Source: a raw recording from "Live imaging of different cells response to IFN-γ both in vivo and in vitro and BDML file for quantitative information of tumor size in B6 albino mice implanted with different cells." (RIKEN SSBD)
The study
Mouse tumour lines carry an interferon sensing probe. Interferon-responsive GAS or ISRE elements drive an mCherry-Akaluc fusion, giving red fluorescence and, with substrate, bioluminescence; the PGK promoter drives a nuclear Turquoise-GL reference, not shown here. Cells were filmed in culture and as subcutaneous tumours.

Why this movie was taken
It is one session (day 4 after implantation) of a B16F10 melanoma cohort imaged on successive days, so the sessions are not independent replicates. Anaesthetised B6 albino mice lie in two rows: upper, parental cells; lower, Ifngr1-/- cells (IFN-γ receptor knocked out in the tumour cells, not the host). GAS is probably the left three mice of each row, ISRE the right three. Left panel: lit reference image; right: luminescence, black-red-yellow-white, square-root scale, fixed contrast, baseline-subtracted and lightly smoothed. 110 frames, 30 s apart, 0 to 54.3 min; frames 11-19 are black filler for a pause (4.5 to 9.3 min). AkaLumine-HCl was injected intraperitoneally at about 5 min, probably in this pause. Changes within the session mainly reflect substrate supply, not new transcription; brightness also depends on tumour size and depth. Nominally 500 µm per pixel, unverified.

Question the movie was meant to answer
Where and when is luminescence detected around substrate injection, and how does it compare between mice, reporters and tumour genotypes?

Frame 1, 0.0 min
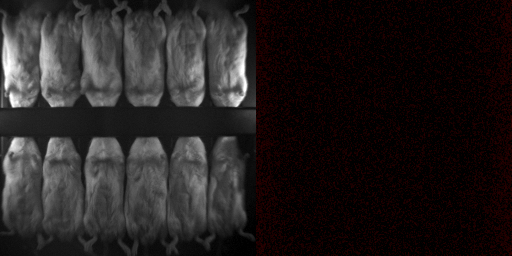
Each mouse carries a young subcutaneous B16F10 melanoma whose cells report interferon signalling as light. In other work, NK and T cells are the main sources of IFN-γ; it binds IFNGR1/IFNGR2 on the tumour cell, JAK1/2 phosphorylate STAT1, and STAT1 dimers drive GAS elements. ISRE is driven mainly by STAT1-STAT2-IRF9 downstream of type I interferon, though IFN-γ can also feed it through IRF1. Here either element makes mCherry-Akaluc, an enzyme that oxidises AkaLumine using ATP and oxygen and emits red to near-infrared light that passes fairly well through tissue.

The lower row's tumour cells lack IFNGR1, so they should be deaf to IFN-γ even though the host can still make and sense it. GAS output should fall most, while ISRE could persist through type I interferon. At day 4, innate cells are probably the likelier IFN-γ source, since T-cell priming is still early.

Now the reporter is unlit: the anaesthetised animals lie with heads toward the central bar, and the luminescence panel holds only scattered noise, with no focus over any body. Without substrate, even abundant Akaluc would be dark, so this is a baseline that says nothing yet about interferon activity or genotype. Tumours cannot be confidently identified in the lit image.

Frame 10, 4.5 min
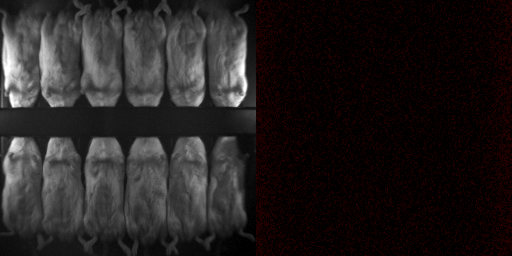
The tumours stay dark throughout these 4.5 minutes, as expected while any Akaluc they have made has no AkaLumine to oxidise. No focus appears over any body in either row. The faint speckle differs from frame to frame and does not follow the animals' outlines; its slight strengthening at the field edges is camera background, not tissue.

The steady darkness adds one point: if these mice received substrate in an earlier session, what remains is too little to give detectable light, although baseline subtraction could hide a weak, constant glow. Light that appears after injection can therefore be attributed mainly to newly delivered AkaLumine. The animals hold their positions under anaesthesia, so later foci should map onto the same bodies unless handling for injection shifts them. Interferon signalling may be under way in the tumours, but this interval cannot show it or separate parental from Ifngr1-/- cells.

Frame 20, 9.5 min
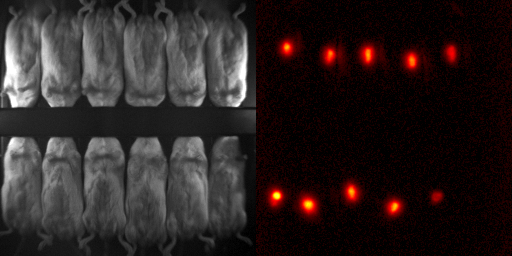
AkaLumine has reached the tumours, and the Akaluc already stored in their cells is now making light. Across the pause, ten of twelve animals go from dark to a compact mid-trunk focus on the same side of the body, as expected for subcutaneous tumours implanted at one site. The abdomen itself does not glow, so light marks where the enzyme is, not the injected substrate. Absorption from the peritoneum and delivery by blood probably took under five minutes, far too fast for new transcription to explain.

Contrary to my expectation for GAS, the left three Ifngr1-/- tumours are at least as bright as their parental counterparts. Basal promoter activity, type I interferon or other STAT inputs could produce this without IFN-γ, but tumour size and uptake could mask a difference. In both rows the fifth mouse (probably ISRE) is dimmest of those lit. The sixth shows no focus; failed engraftment, poor delivery or low Akaluc cannot be separated.

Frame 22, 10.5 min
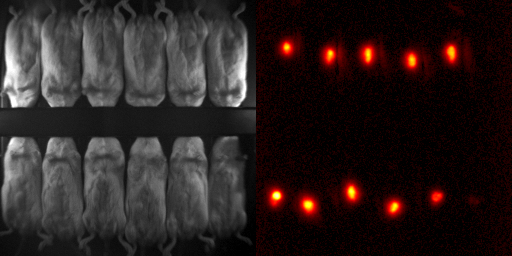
AkaLumine is still pouring into every lit tumour, and Akaluc output rises fastest in the two that had looked weak. In this one minute both fifth tumours brighten about three and a half times, and the fifth parental one draws level with its third and fourth neighbours, while the fifth Ifngr1-/- tumour remains weaker than the rest of its lit row. The other eight also climb, by roughly a quarter to two thirds, so none has yet balanced substrate supply against use; they are simply farther up the curve. Left-to-right injection could explain this staggering, though uptake and blood flow could contribute.

A faint focus also emerges over the sixth Ifngr1-/- mouse at the expected flank site. It is probably a small, low-Akaluc or late-supplied tumour, although scattered light from its neighbour cannot be excluded. The sixth parental mouse still lacks a clear focus; the faint bands along some parental flanks are probably light from adjacent tumours.

The fifth parental tumour's dimness at first light was therefore largely a matter of timing, not low reporter expression. Genotype and reporter comparisons should wait until the curves level off.

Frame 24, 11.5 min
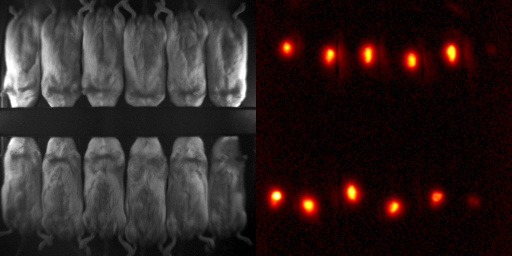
All the tumours are still gaining substrate, and with this minute's rise every animal has a detectable Akaluc source. A very faint focus appears in the sixth parental mouse, barely above noise at 11.0 min and clearer by 11.5. It sits at the same flank position as the other implants and apart from the light band along the edge facing its bright neighbour, so it is probably its own tumour. That makes complete engraftment failure less likely, leaving a small tumour, low Akaluc or slow delivery.

The sixth Ifngr1-/- focus strengthens about fourfold and becomes more distinct, which weakens the scattered-light explanation. The fifth parental tumour gains about two thirds and is now the brightest of its row; its Ifngr1-/- counterpart gains more than half but stays weaker. Delivery is slowing unevenly elsewhere: the second and third parental and third Ifngr1-/- tumours still rise by about a third, while the first parental and the second and fourth Ifngr1-/- tumours rise by only about 5 to 15%, closer to a balance between AkaLumine supply and use.

Both sixth mice being weak, whatever their tumour genotype, suggests a shared delivery or implantation factor rather than loss of IFNGR1.

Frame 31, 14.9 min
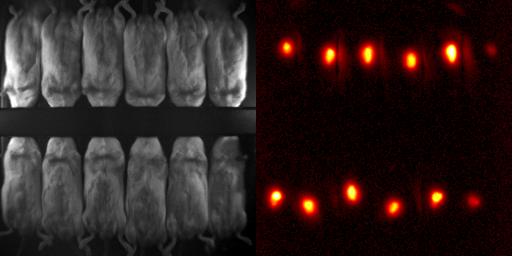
AkaLumine is still accumulating in most tumours, but supply is levelling off in some. The fifth parental tumour gains about 70% and is far the brightest animal, and the fifth Ifngr1-/- tumour more than doubles and overtakes the fourth in its row. Its low early output was thus largely timing, as with its parental counterpart, although a twofold gap between the pair remains. Among the early-lit tumours, the second and third parental ones add 30 to 40%, whereas the first, second and fourth Ifngr1-/- tumours gain 10% or less. Those Akaluc pools have probably come close to their peak substrate supply.

Both sixth tumours strengthen four- to fivefold and keep their flank positions, which further supports genuine implants. They remain far dimmer than the rest, and the square-root scale understates that gap. Slow delivery contributes, but little tumour tissue or low Akaluc probably does too.

The band between the fourth and fifth Ifngr1-/- mice strengthens as the fifth tumour brightens, which fits tumour light scattering off a neighbour's flank rather than another Akaluc source.

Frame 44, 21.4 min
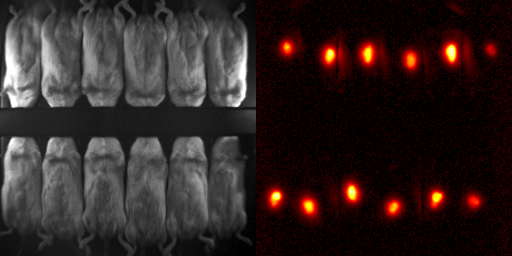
Substrate supply to the tumours is now diverging: the last-lit implants still gain AkaLumine while several tumours of both genotypes have passed their peak. Both sixth tumours about double, though they remain weakest in their rows. The fourth parental tumour fades most, losing nearly a third of its light; the first parental loses about a fifth, and the fifth parental and the first, second and fourth Ifngr1-/- tumours lose about a tenth to a sixth. The second and third of the parental row and the third and fifth of the Ifngr1-/- row stay within about 5% of where they were.

A decline over minutes probably means AkaLumine is being cleared or consumed faster than it arrives. Reduced perfusion or oxygen under anaesthesia could also contribute, but falling interferon signalling is unlikely to act this quickly on stored Akaluc.

Within the fifth Ifngr1-/- tumour, the tail-side part gains while the rest slips slightly, so substrate seems to arrive late in one region of a single implant.

The fourth parental and Ifngr1-/- tumours are now about equal because one fell, so each tumour's own peak is a fairer comparison than any shared moment.

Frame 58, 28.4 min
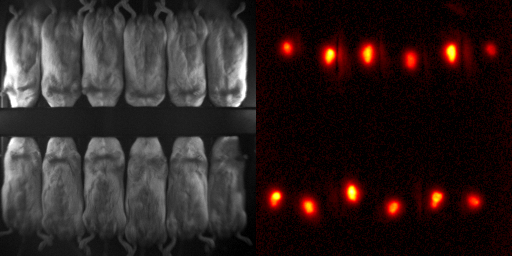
AkaLumine supply is now past its peak in ten of the twelve tumours, and output falls in both genotypes. Over these seven minutes the parental tumours lose from about 10% (second) to nearly 40% (fourth), and the first five Ifngr1-/- tumours lose about 10 to 25%. The square-root display makes these losses look smaller than they are. Stored Akaluc should change little over this time, so falling substrate, or less oxygen or ATP in the tumour, is more likely than lost interferon signalling. The ranges overlap, so the decline is not a parental feature and gives no evidence of an IFNGR1 effect.

The fourth parental tumour has already fallen to less than half its peak, about 12 minutes after it. That is much faster than the roughly 40 min serum half-life reported for AkaLumine in mice [PMC4911627], so something particular to that animal, such as a smaller absorbed dose or poorer tumour perfusion, probably adds to clearance.

Both sixth tumours still gain about a fifth, consistent with slow delivery. In the fifth Ifngr1-/- tumour the head-side part fades while the tail-side part holds, so its lobes become distinct, probably because substrate reaches its regions at different rates.

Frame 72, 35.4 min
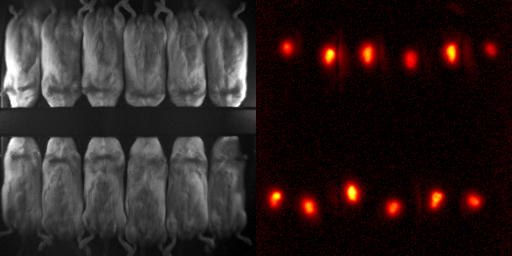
Substrate-limited output keeps falling in nearly every tumour of both genotypes. Over these seven minutes the first five parental tumours lose about 12 to 31%, most in the fourth and fifth, and the first five Ifngr1-/- tumours lose about 7 to 22%, least in the third and fifth. The fifth parental tumour no longer stands above the second. The smooth decline, without a sudden step, fits AkaLumine being cleared or used faster than the peritoneum resupplies it, though a gradual drop in perfusion or oxygen would look similar. The parental row falls somewhat faster as a whole, but with such spread between neighbours that gap cannot be assigned to IFNGR1.

The fifth parental tumour lit late yet has fallen below half its peak before neighbours that lit early, so onset time does not predict decline; absorbed dose, blood flow and clearance probably vary by animal.

The sixth Ifngr1-/- tumour still gains about a tenth and the sixth parental one is level. In the fifth Ifngr1-/- tumour the tail-side lobe brightens slightly while the head-side part dims, so its uneven light is changing rather than fixed: part of the implant fills and empties later, perhaps because it is deeper or less perfused.

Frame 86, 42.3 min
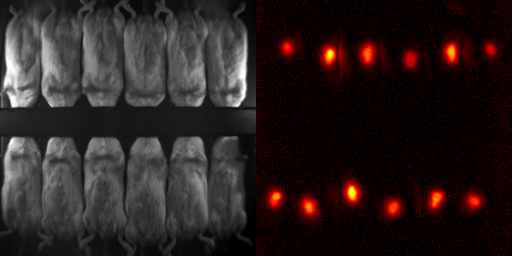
Akaluc output continues to fall in both genotypes, and even the slowest Ifngr1-/- implant has now passed its peak. The sixth Ifngr1-/- tumour topped out at about 37 min and loses about a tenth over the interval; only the sixth parental tumour, the faintest, is nearly level. The rest of the parental row loses about 9% (second) to 32% (fourth), and the rest of the Ifngr1-/- row about 11 to 24%. The third Ifngr1-/- tumour, which fades slowly, is now the brightest of all twelve, while the first in its row has dropped to well under half its peak.

The same drift in both genotypes supports a shared pharmacokinetic cause, with AkaLumine cleared or used faster than the peritoneum replaces it; a slow fall in perfusion or oxygen under anaesthesia remains possible.

The foci keep their places, but light inside the fifth Ifngr1-/- tumour goes on shifting toward the tail, and its two parts are now nearly equal. The Akaluc-bearing tissue is probably unchanged, with substrate lingering longer in one region. The Ifngr1-/- tumours still glow about as strongly as parental ones, so this session gives no visible sign that output depends on IFN-γ sensing.

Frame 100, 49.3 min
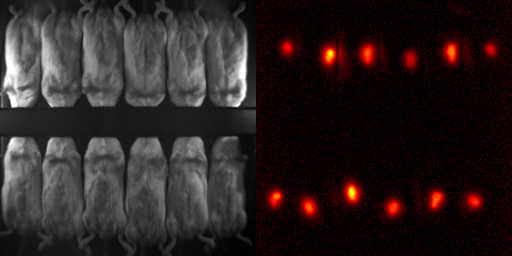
Almost every tumour in both genotypes keeps losing Akaluc output at a similar pace, as expected if AkaLumine is being cleared or used faster than it arrives. Over these seven minutes each row as a whole loses about 17%; most single tumours lose between a tenth and a quarter. The fourth parental tumour fades to about the level of the weak sixth, which alone stays level. The faint bands beside the second and fifth parental tumours weaken with the tumours themselves, consistent with tumour light scattered off neighbouring flanks.

The sixth Ifngr1-/- tumour now declines too, by about 14%. It has come to about three quarters of the fourth in its row, mainly because the fourth has faded from its own earlier peak. Compared peak to peak, both sixth tumours remain the weakest of their rows, so slow delivery delayed them but little tumour tissue or low Akaluc probably also limits them. With one such pair, the difference between them cannot be assigned to IFNGR1.

In the fifth Ifngr1-/- tumour the tail-side lobe now matches the head-side part it lagged so far behind at first light.

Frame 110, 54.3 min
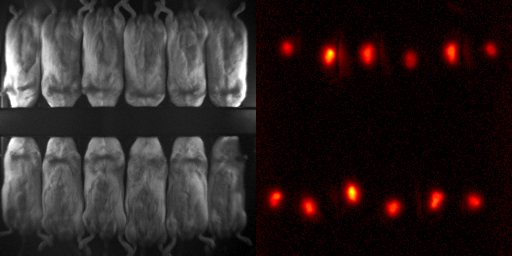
The tumours' Akaluc output is still drifting down, with substrate loss outpacing supply in both genotypes. Over these five minutes each row loses about a tenth, single tumours from about 4% (third Ifngr1-/-) to 19% (fourth parental), and no tumour relights or goes dark. Over the session, though, the loss is large: most tumours end at a fifth to three fifths of their own peak, the fourth parental at about an eighth, and only the late sixth tumours keep more. All twelve still glow about 45 to 50 minutes after injection, so AkaLumine, oxygen and ATP remain sufficient for light in both genotypes.

The session ends with Akaluc light confined to the implants and Ifngr1-/- tumours about as bright as parental ones, with the third Ifngr1-/- and second parental tumours brightest. The probable GAS and ISRE groups overlap in brightness, despite weaker parental fourth and sixth tumours. Basal promoter activity or IFN-γ-independent signalling could sustain this light, but unequal tumour mass, depth and substrate delivery could hide a real IFNGR1 effect. Comparing peak light per tumour cell, ideally across days, would test that better than any single time point here.

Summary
B16F10 cells carrying GAS or ISRE reporters store interferon-driven output as Akaluc, which stays dark until AkaLumine, oxygen and ATP are all available. Before injection (0-4.5 min) no tumour was detectable. By 9.5 min, just after the pause, ten implants were already alight, so stored enzyme, not new transcription, made the signal. All of them were still rising; both fifth tumours climbed steepest, until about 15 min, and both sixth tumours emerged between about 10 and 11.5 min. Light came from one flank site per animal, apart from faint patches and bands that rose and fell with the tumours, probably scatter.

Ten tumours peaked between about 14 and 23 min, in both genotypes, then declined; the sixth parental peaked near 30 min and the sixth Ifngr1-/- near 37 min. The fall was substantial, though the square-root scale softens it: the ten ended at about 12 to 60% of peak. The fourth parental halved within about 12 min of its peak, faster than the roughly 40 min serum half-life reported for AkaLumine [PMC4911627]. All twelve still glowed at 54.3 min.

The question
The movie answers where and when clearly, and the comparison only partly. Onset falls within the pause for ten tumours, and just after it for the last two. Parental and Ifngr1-/- tumours overlap in brightness: summed light is nearly equal at 21.4 min and somewhat higher in the Ifngr1-/- row at 54.3 min. Peaks overlap between genotypes and between the probable GAS and ISRE groups. Rankings change (the fifth parental is brightest from 14.9 to 28.4 min, the third Ifngr1-/- by 42.3 min), so one time point misleads and each tumour's peak is fairer. Tumour mass, depth and delivery are uncorrected, with about three mice per group, so an IFNGR1 effect is neither shown nor excluded.

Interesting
1. Ifngr1-/- tumours, including the probable GAS ones, glow about as strongly as parental ones. Their reporters may have basal activity or respond to type I interferon or other STAT inputs; unphosphorylated STAT complexes and IRF1 can sustain basal expression of interferon-stimulated genes [PMC5985295]. I am confident of the light, not its cause. Test with IFNAR blockade, JAK inhibition and element-mutated reporters, normalised to tumour-cell number.

2. The fourth parental tumour falls to about an eighth of its peak while the second keeps about 60% (14-54.3 min). In the day 3 session the tumour in the fourth position kept about half, so this is probably not a fixed trait of that tumour; absorbed dose or perfusion that day may differ. The fade is clear; the cause is a guess. Test with repeat intravenous AkaLumine, perfusion and hypoxia imaging, and a constitutive Akaluc control.

3. Light inside the fifth Ifngr1-/- tumour shifts toward the tail: the tail-side lobe is about a fifth as bright as the head-side part at 9.5 min, equal by 49.3 min and slightly brighter at the end. The tail-side lobe peaks near 30 min, the head-side part near 15 min. The focus at this position drifts the same way in the day 3 and day 5 sessions. Slower substrate exchange in a less perfused or deeper region is a likely cause. The shift is clear despite coarse resolution; its cause is a guess. Test by sectioning for mCherry, the Turquoise-GL reference and vessels, with a perfusion dye.

